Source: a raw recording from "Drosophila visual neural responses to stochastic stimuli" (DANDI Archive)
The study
The authors altered ion channel expression in single cell types of the Drosophila motion-detection circuit, to ask how input timing sets the speed tuning of direction-selective T4 (light edges) and T5 (dark edges) cells. T4 is excited by Mi1 and Tm3 and inhibited by Mi4 and CT1.

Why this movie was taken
It is one of many recordings collected to compare manipulated flies with controls, and was not chosen for what it shows. By its label (T4T5_GC6f_Tm3) it is a control: Tm3 driver, no manipulation. The optic lobe of a living female was imaged by two-photon (930 nm); T4 and T5 carry GCaMP6f, brighter as calcium rises. Left: fluorescence, fixed contrast. Right: dF/F against each pixel's 25th percentile in the clip, -37.1% (black) to +543.1% (white), dim pixels damped. Clip 0 to 59.69 s, 195 frames, each averaging 4 raw frames (about 0.31 s at the stated 13 Hz; a header says 3 Hz, taken as an error), so faster changes are blurred. Only raw frames 1-780 of 12762 are included. Visual stimuli were used, but what was shown and when is not stored. Stripes or uniform flicker are probably stray stimulus light. Apparent prior motion correction can leave jumps and black margins. Smoothed 1 px, enlarged 2x; scale unknown; orientation may be rotated or mirrored; bleaching uncorrected.

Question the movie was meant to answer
Does T4 and T5 calcium signal change during the session in a control fly, and if so where, when and for how long?

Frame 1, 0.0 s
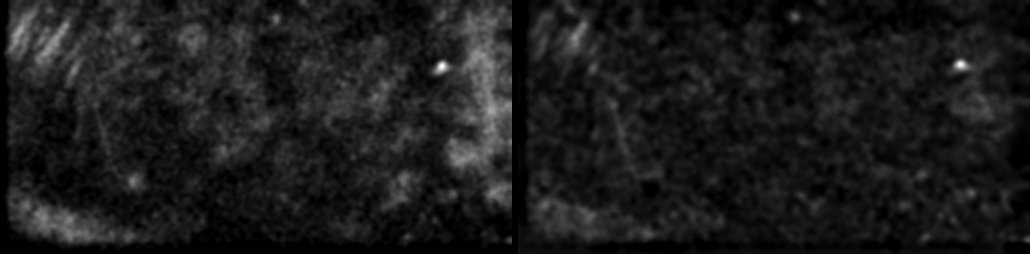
T4 and T5 cells compute the direction of visual motion. In each column of the fly's visual map, T4 dendrites in the medulla compare fast excitation from Mi1 and Tm3 with inhibition from Mi4 and CT1, while T5 dendrites in the lobula do a similar comparison for dark edges. From other work, both send axons to the lobula plate, where four layers each collect cells preferring one direction [PMC5582866], and both keep their cell bodies in the cortex beside it [PMC6797552]. Depolarization opens calcium channels, so GCaMP6f reports their activity, smoothed by the indicator and by averaging. Tm3 is unmanipulated here, so this fly shows how the circuit behaves with normal input timing.

At the start, most of the T4/T5 population is near its resting calcium: the broad, mottled neuropil, probably axon terminals, lies close to baseline in dF/F. The rounded profiles along one side fluoresce strongly with little dF/F, as expected of resting cell bodies filled with indicator. The parallel fibres in one corner, a thin neurite and the band in the adjacent corner are modestly raised, perhaps the tail of a response that began before the clip. One compact spot beside the cell bodies is also raised, but so small a structure can gain dF/F from a slight shift of the tissue. One frame cannot identify layers or link any signal to a stimulus.

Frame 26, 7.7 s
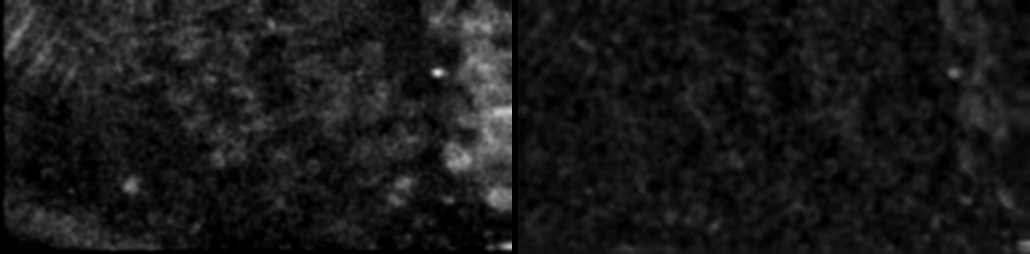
The T4/T5 population stays near resting calcium for these eight seconds, with no coordinated rise anywhere in the neuropil. The signals raised at the start decline early: the neurite is lost within about 0.6 s, the corner band within 0.9 s and the parallel fibres by about 1.2 s, while the cell bodies and compact spots keep their places. That staggered fall fits calcium being cleared at the tail of an earlier response, although a small movement in the first frames may add to it. A neurite that disappears from the fluorescence need not have left the focal plane, because GCaMP6f is dim at low calcium.

The compact spot beside the cell bodies stays bright while its dF/F drops to a weak remnant, so its early signal was probably not activity. The cell bodies show only faint dF/F, partly along their edges, which slight drift would produce. T4 and T5 respond to motion rather than to steady light, so this quiet fits a period without an effective moving stimulus. The even background, probably stray light from the display, sinks slightly and then holds steady, which agrees.

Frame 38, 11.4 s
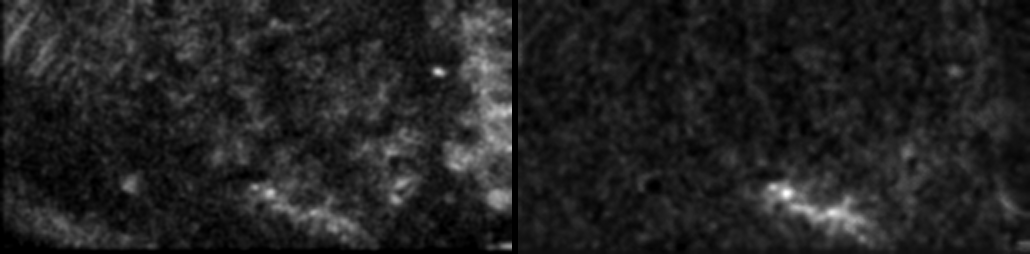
A front of calcium starts to travel through the T4/T5 terminals. From about 9 s the even background brightens by a similar amount in labelled and unlabelled tissue, so it is probably stray light from a display that is getting brighter. The thin neurite and corner band rise with it, peak at about 9.5–9.8 s and are nearly back to rest by 10.8 s. Beads, probably varicosities, then light up at the neuropil margin on the band side at 10.8 s, and by 11.4 s a branched strip has appeared farther inward while those first beads dim and most of the population stays near baseline.

A bright edge moving across the eye would do this by exciting neighbouring columns in turn, and T4 cells answer moving brightness increments [PMC5582866]. The stimulus itself is not recorded, so this is an inference. A shift in focus explains it poorly, because the cell bodies and compact spots keep their places and their texture while the front moves. Four of five other control flies in this dataset also respond most strongly within a second of 12 s, as a shared stimulus would produce.

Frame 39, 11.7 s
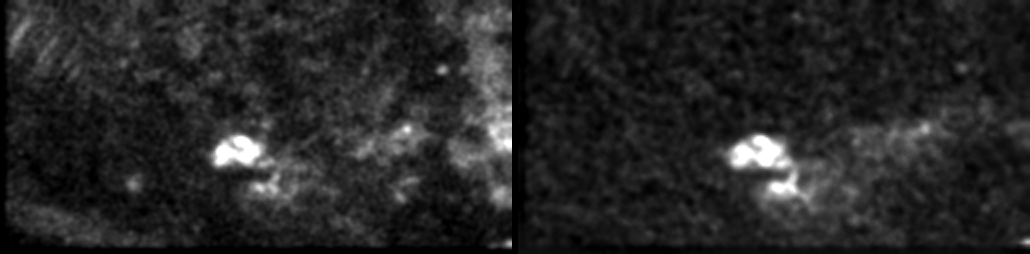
The calcium front moves on to the next T4/T5 terminals within a single 0.3 s frame. The far part of the branched strip falls almost to baseline, while its near end stays active and joins, through a thin neck, a compact lobed structure farther from the band-side margin. That structure was silent a moment ago and now exceeds the top of the dF/F scale. Its lobes and neck suggest the swollen terminals of one or a few cells, with many calcium channels open at once.

A weaker, diffuse band also rises from the active site toward the cell bodies, and cell bodies at about that level brighten slightly. These are probably cell-body fibres, which in T4 and T5 cross the lobula plate to reach the terminals and dendrites [PMC6797552], so several parts of the same cells may be raised together. The strip's loss is quick for GCaMP6f, but an edge that has passed would leave those columns without drive. The landmarks shift only slightly, so the handover fits neighbouring columns being excited in turn.

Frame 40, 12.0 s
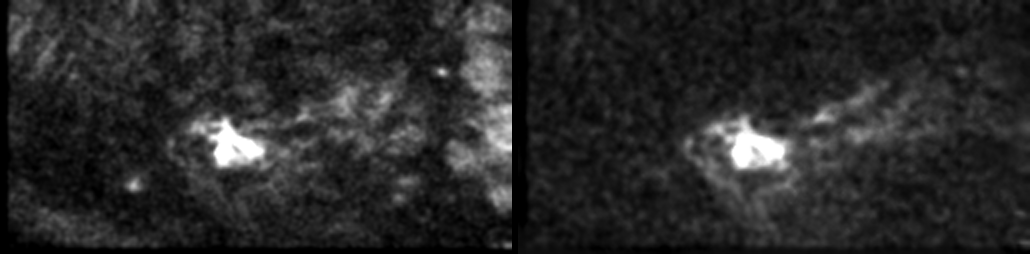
The calcium front keeps advancing through the T4/T5 terminals away from the band-side margin. The lobed structure still exceeds the top of the dF/F scale and the gaps between its lobes mostly fill in, so whether calcium is still climbing cannot be read. Behind the front, the near end of the earlier strip and its neck fade to a weak trace. On the far side from the cell bodies a fine mesh appears, with faint curved neurites beneath it. The diffuse band toward the cell bodies sharpens into oblique strands, probably bundled cell-body fibres of several active cells.

Activity that rises ahead and fades behind is what successive excitation of neighbouring columns produces, although the stimulus driving it is inferred rather than recorded. Each site stays strongly active for only about two frames, roughly 0.6 s, which is short for a passing edge seen through GCaMP6f but plausible. The landmarks remain recognizable, and the background brightening that accompanies the front continues.

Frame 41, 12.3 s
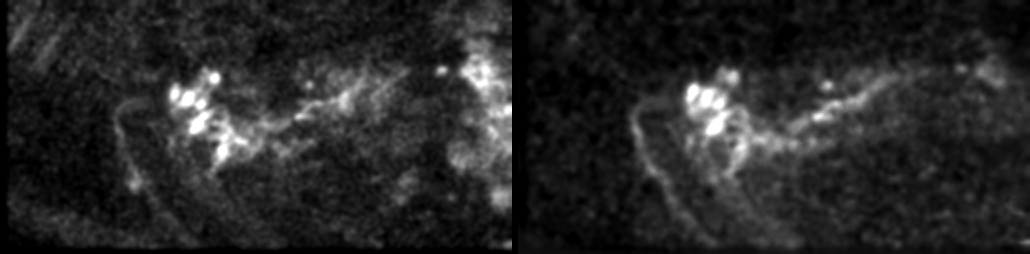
The calcium front reaches the next group of T4/T5 terminals, and other parts of the same cells now appear with it. The lobed structure has given way to a moderately active branched mesh, while just ahead of it a cluster of separate beads exceeds the top of the dF/F scale, probably varicosities with high calcium. A continuous strand runs from the mesh to the cell-body layer, where several cell bodies brighten by roughly three-quarters above rest. A long, thin neurite arcs along the other side of the active site, away from the cell bodies.

Cell body, connecting strand, terminals and an outgoing neurite are thus raised together, as expected if whole T4 or T5 cells are depolarized. The replacement of one branched shape by another is fast, but it continues the same steady advance, so it fits the next columns' terminals taking over. The corner band and parallel fibres dim for two frames from here, so a brief movement of the brain probably accompanies this moment; it does not explain the advance.

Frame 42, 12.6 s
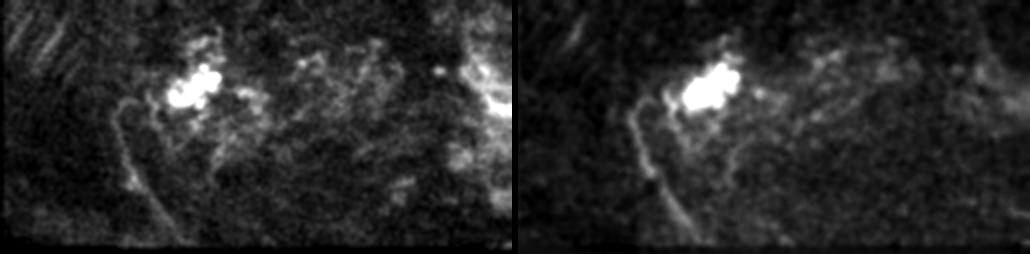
The calcium front moves further through the T4/T5 terminals, toward the side where the parallel fibres lie. Where separate beads stood at 12.3 s, a solid lobed mass now exceeds the top of the dF/F scale. It covers the upper beads and the gaps between them, probably because neighbouring varicosities are filling with calcium together. Behind it, the lowest bead disappears and the branched mesh and its strand toward the cell bodies break into faint, scattered spots, as they would once the edge has left those columns.

Several cell bodies beside the neuropil are now at their brightest, so the response is not confined to terminals. The long thin neurite keeps its bend and stays raised for a second frame, so calcium in it is probably truly elevated. A shorter process appears between it and the mass, perhaps linking them. The corner band is still dim, so a small movement continues, and the mass's exact outline should not be over-read.

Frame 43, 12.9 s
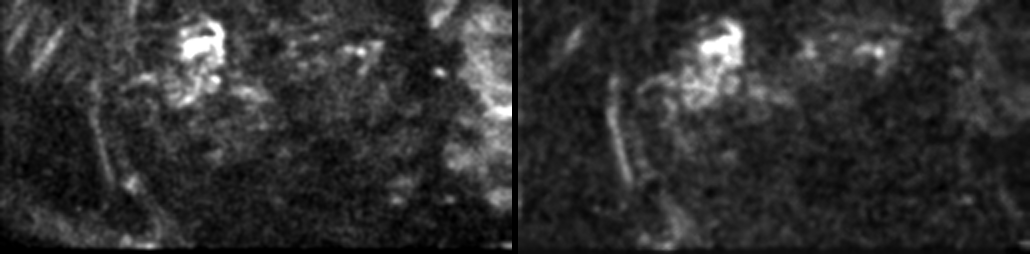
The calcium front continues toward the fibre side of the T4/T5 neuropil, leaving a fading trail. The solid mass of 12.6 s is replaced, slightly farther along, by a hooked segment still above the top of the dF/F scale, with a looped mesh of moderately active thin processes behind it. The leading terminals are therefore still strongly driven while those just passed are being cleared.

A small cluster of processes nearer the cell bodies brightens at about the same level as the hooked segment. It could be a second layer of terminals answering the same stimulus. The cell bodies are still bright but have begun to dim. The long neurite now shows as a straight segment slightly to its outer side, while the compact spot it seemed to run through stays put, so that spot may not belong to it. The corner band and fibres have regained their brightness, so the brief movement of the last two frames has largely ended while the front keeps its course.

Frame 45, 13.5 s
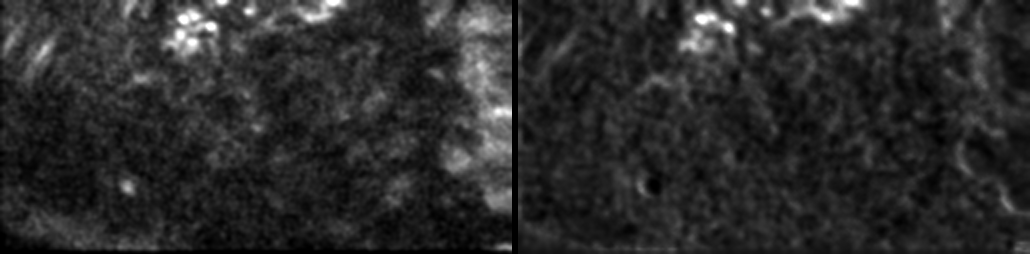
The calcium front reaches the fibre-side margin of the T4/T5 neuropil and begins to leave the field. The looped mesh, the long neurite and its base in the corner band dim at 13.2 s and are almost gone from dF/F by 13.5 s, roughly in place, as GCaMP6f would as calcium is cleared. The hooked segment becomes two bars and then separate beads at the margin, of which only some still exceed the top of the dF/F scale.

At the same level, but nearer the cell bodies, a curved process at the field's edge is very bright for two frames, probably terminals of another strip driven by the same passing edge. The cell bodies are fading over about a second, more slowly than the fine terminals, as their larger volume would predict. Since 10.8 s the front has crossed the whole visible neuropil at a nearly constant pace, in about 3 s, which is the signature of motion mapped onto a retinotopic array. Thin rims along the cell bodies are better explained by a slight sideways movement than by calcium.

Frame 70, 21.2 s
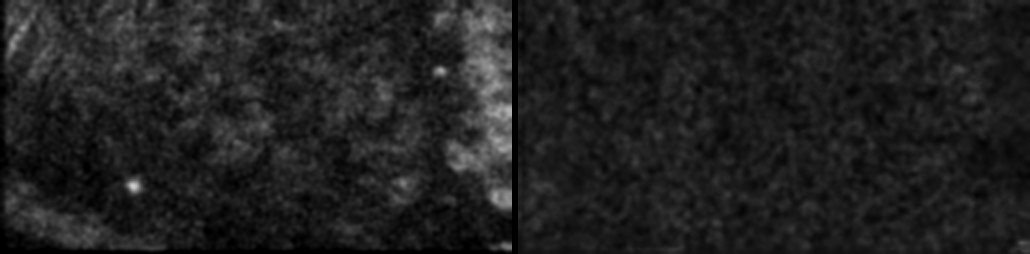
The T4/T5 population returns to resting calcium and stays there. The last beads at the fibre-side margin and the curved process are gone by about 14.8 s, and the cell bodies reach rest at about the same time or slightly later. Pumps and buffers can clear calcium from GCaMP6f on that timescale.

The even background remains raised until about 21 s. It has risen by a similar amount in bright, dim and unlabelled tissue, so it is probably stray light from a display that has become bright and stays bright, and the slightly raised dF/F floor should not be read as calcium. If so, the quiet is informative: T4 and T5 respond while an edge moves, not to steady brightness. The mottled neuropil and cell bodies look much as in the earlier quiet period, so the passing front left no lasting change.

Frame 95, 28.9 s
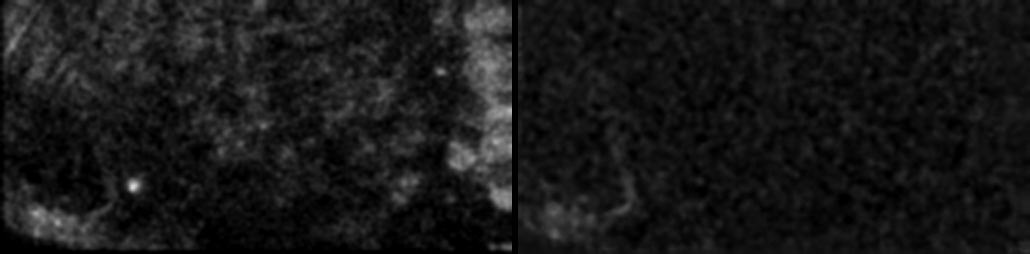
A second, weaker calcium front crosses the T4/T5 terminals in the same direction as the first. After quiet to about 22 s the even background falls, half of the way by about 24 s, so the display is probably darkening. Processes at the band-side margin light up at 23.1 s, a bead cluster farther in is strongest at 23.7 s, and diffuse patches follow in the middle at 24.0 s and nearer the fibre side by 24.3–24.6 s. Cell bodies at that level rise by about 40% and then fade. A dark edge crossing the visual field would do this through T5 cells, which answer brightness decrements [PMC5582866], but the stimulus is inferred.

Other T4/T5 processes follow a slower course. A short neurite beside the parallel fibres is bright from 22.2 s, weakens, forks by 25.2 s and fades by about 28 s. The corner band climbs from about 25 s, peaks near 27.7 s and, with a thin curved neurite, is still raised at 28.9 s. The band may sample another part of the visual field or belong to another neuropil; the movie cannot say which.

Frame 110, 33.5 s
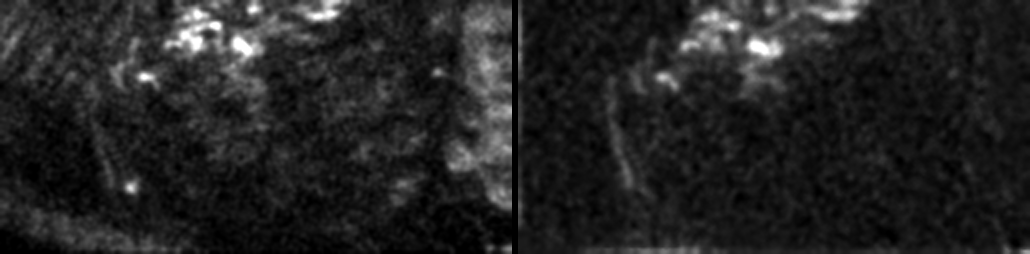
A third calcium front enters the T4/T5 neuropil, this time from the fibre-side margin, opposite to where the first two began. The curved neurite and corner band are nearly back to rest by 29.5 s, and the population stays quiet until 32.6 s. The even background then starts to brighten again, and within about 0.6 s a broad group of terminals at the fibre-side margin shows very strong signal, the brightest reaching the top of the dF/F scale. They form several clusters of beads, probably varicosities of more than one cell. A faint patch just inward of them is also raised, perhaps the leading edge of the response.

A straight neurite appears at the same time, ending near the compact spot by the band. The cell bodies and compact spots keep their positions and texture, so calcium entry is a better explanation than a shift in depth. A bright edge now moving the other way would start at this end of the retinotopic map, but the direction of the stimulus is not recorded.

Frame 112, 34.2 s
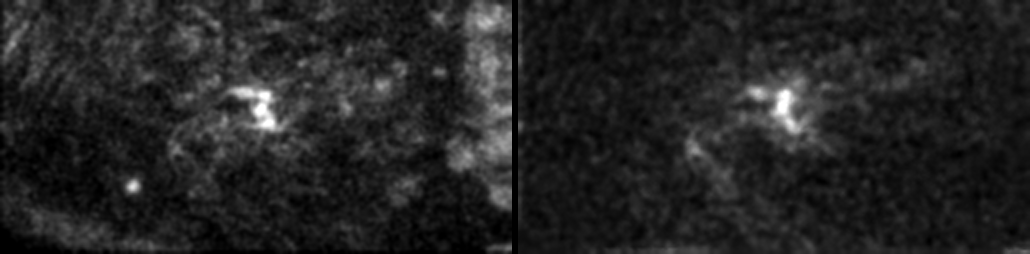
The calcium front moves inward from the fibre-side margin, the reverse of the direction taken by the first two. The beaded margin clusters dim at 33.8 s and are almost gone by 34.2 s, while the faint patch ahead of them becomes a bright, two-armed segment and then a zigzag with parts exceeding the top of the dF/F scale. Terminals thus rise in turn as the response reaches them and are cleared within about 0.6 s. A separate spot nearer the band appears, then gives way to a faint loop of thin processes, and the straight neurite fades in place over two frames.

At this level the active strip lies closer to the cell bodies than the strip that carried the first front. In other work, adjacent lobula plate layers represent opposite directions of motion [PMC7069908], so the two fronts may have used neighbouring layers. The cell bodies and other landmarks keep their texture throughout, so the change of shape fits successive terminals being driven rather than the focal plane moving.

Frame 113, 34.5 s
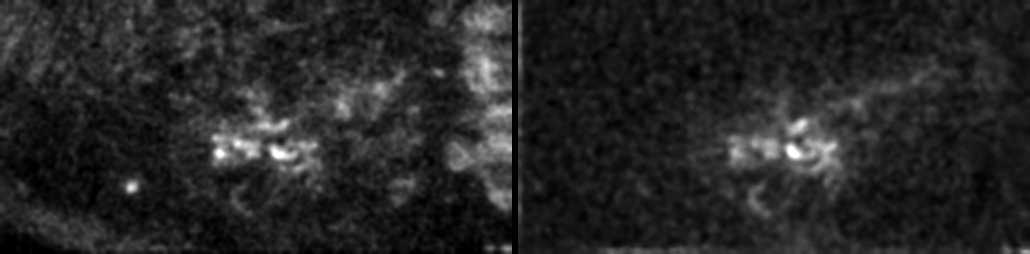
The calcium front advances past the middle of the T4/T5 neuropil, toward the band side. The zigzag segment is replaced by a very bright bead farther along that continues into thin curved branches and a forked end. A row of moderately active lumps, probably varicosities, lies to one side of it. The loop seen a moment ago is gone and a small curved process appears below the row. The wider stretch of signal need not mean that more cells are active, since trailing and leading terminals overlap within one 0.3 s frame.

A faint strand again runs from the active site to the cell-body layer, where some cell bodies brighten by about a quarter for a moment. Like the strand of the first front, it is probably a bundle of cell-body fibres. The cell bodies' positions and texture are otherwise unchanged, so successive excitation of neighbouring columns explains the advance better than movement does.

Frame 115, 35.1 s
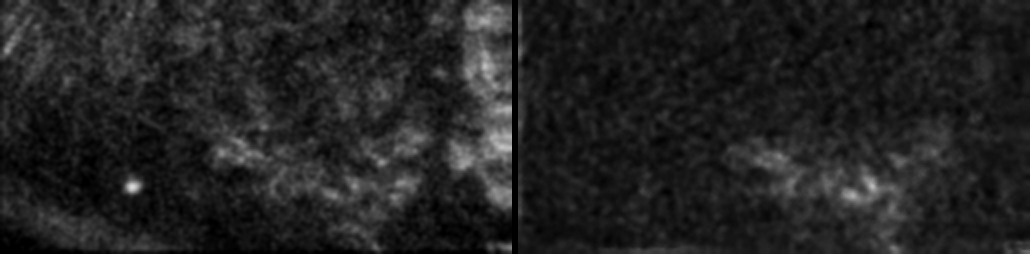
The calcium front nears the band-side margin of the T4/T5 neuropil and weakens. At 34.8 s the row of probable varicosities brightens and fills into a compact mesh at nearly the same site, while the very bright bead, its forked branches and the strand toward the cell bodies are mostly lost. A ring and a short bar, probably parts of swollen terminals, appear beyond them in the direction of travel.

By 35.1 s the mesh is a faint trace, and a diffuse, moderate signal spreads farther along, toward the margin. Terminals first rise and then fall at nearly fixed sites within 0.3–0.6 s, so the advance is built from local calcium entry and clearance rather than from one structure moving. The cell bodies and the compact spots hold their places and the background light is still rising, in step with an edge that is probably still moving across the display.

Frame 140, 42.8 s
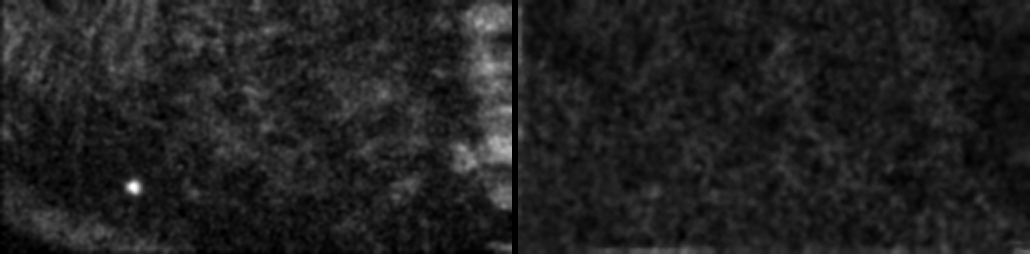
The T4/T5 population returns to resting calcium by about 37 s and stays close to it. The front leaves through the band-side margin, where a weaker patch of processes is raised at 35.4–36.0 s with a small bright point beside the cell bodies; both fade over the next second. The crossing took about 3 s, as the first one did in the other direction.

The even background settles at its brighter level and stays there without further response, so steady light again fails to drive these motion cells. At 42.8 s the neuropil is very slightly uneven in dF/F, barely above the noise and not a renewed response.

A slow change does build up across the clip. The compact spot beside the cell bodies has faded to about a third of its early brightness, while the one near the band has more than doubled at a fixed position, as a gradual drift in depth would cause. That drift takes tens of seconds, far too slow to produce the fronts.

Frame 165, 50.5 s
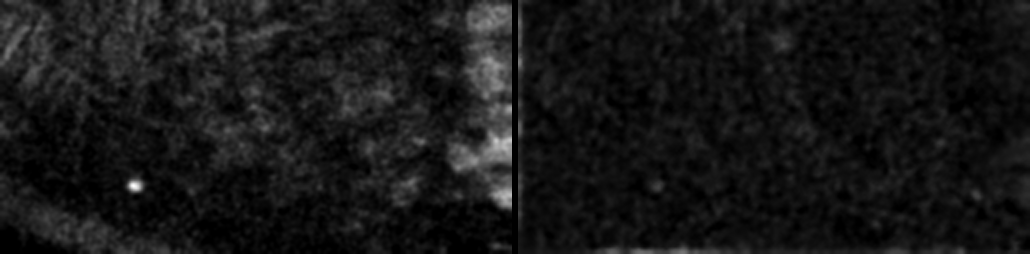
A fourth, weaker calcium front crosses part of the T4/T5 array, from the fibre side toward the band side, and then clears. The even background falls from about 45 s, half of the way by 48 s, so the display is probably darkening and a moving dark edge could be driving T5. A small patch near the fibre-side margin rises at 45.5–45.8 s, then a mottled patch farther along and a neighbouring cell body at 46.5–46.8 s. From 47.4 s beads near the band-side margin brighten, with a long thin neurite, and other cell bodies reach about 70% above rest by 47.7–48.0 s.

The beads and neurite are almost gone by 48.9 s, while the brightest cell bodies dim in place over about 2–3 s, as slower clearance from a larger volume would predict. The rounded profiles with dim centres are cell bodies whose nuclei exclude GCaMP. Their outlines and the compact spot hold steady, so calcium explains this better than movement. One small patch near the fibre-side margin stays faintly raised, unlike the rest.

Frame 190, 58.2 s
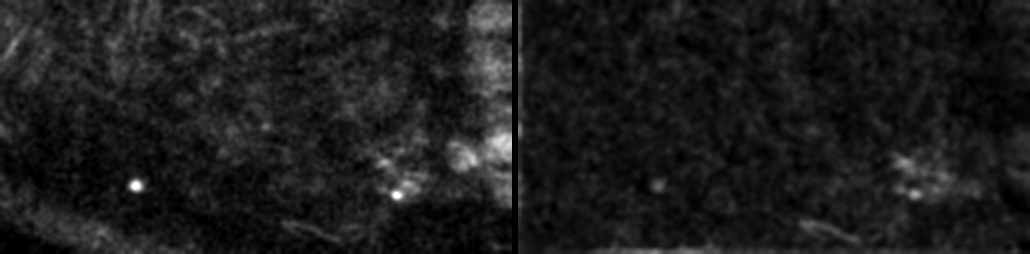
A new response begins in the T4/T5 cells near the band-side margin while the rest of the array stays at rest. After quiet to about 54.2 s the even background slowly starts to brighten, as it did before the strong fronts, so a bright edge is probably entering the field. A thin process near the band-side margin is faint at 55.7 s and brighter by 56.6 s, and two neighbouring cell bodies rise by about a third over the same second. By 58.2 s these have dimmed somewhat and a cluster of beads, probably varicosities, is strongly raised beside them, while a thin neurite lies near the earlier process in a different shape.

Calcium may thus have risen first in cells whose terminals lie outside this plane and then in terminals within it. One frame at about 57.2 s is shifted slightly sideways, which accounts for the edges that fall below baseline there, but the compact spot and cell-body outlines then return to place. The ring among the profiles is a cell body with a GCaMP-poor nucleus.

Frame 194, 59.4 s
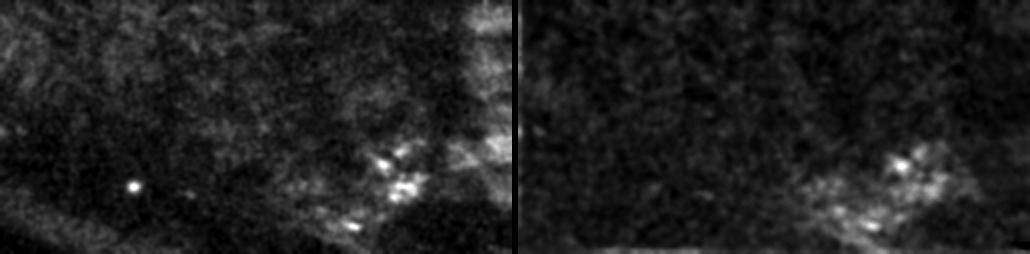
The T4/T5 response grows and begins to spread inward from the band-side margin, and it is still strong as the clip nears its end, so its full duration cannot be read. The beads brighten close to their original positions from 58.2 to 58.8 s, and the thin neurite keeps its shape while its visible part lengthens until it appears to reach them. It may therefore belong to one of the same cells. Growth over several frames at a fixed site fits calcium entering these branches.

At 59.1 s the signal forms a band along the margin with a new bright bead as the neurite fades. By 59.4 s the upper bead is strongest and a diffuse mesh spreads inward, toward the fibre side. The compact spot keeps its place and brightness, so movement is not needed to explain the spread. With the background still brightening, this looks like the start of another front in the direction of the first, driven by a bright edge that is inferred, not recorded.

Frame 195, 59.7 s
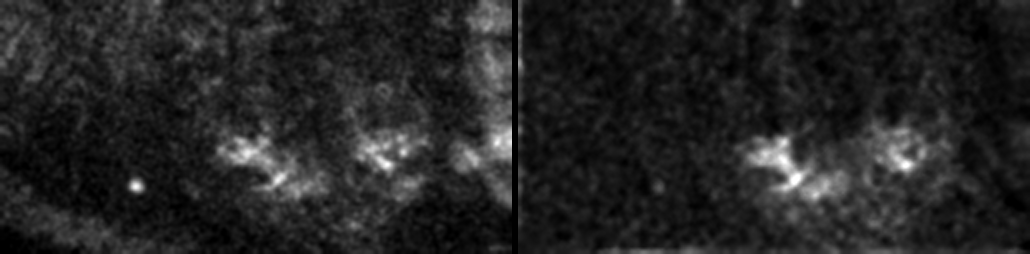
The calcium front reaches T4/T5 terminals farther from the band-side margin, and the clip ends with that signal still strong. Within one frame a thick branched process with a bright junction appears where almost nothing stood at 59.4 s, near the site the first front occupied at 11.7 s. A second active patch lies beside it, nearer the cell bodies, where the upper bead site becomes a compact mesh of spots, while the bright beads along the margin are lost. Two side-by-side strips answering together could be two lobula plate layers, but no layer boundary is visible.

The cell bodies and compact spot hold their places, so neighbouring columns excited in turn explain the jump well.

Over the minute, five responses came roughly 10–13 s apart. Strong ones accompanied a brightening background and weak ones a darkening one, and the first four each crossed the map before the array returned to rest. The clip therefore shows no lasting T4/T5 change, only responses that travel and clear.

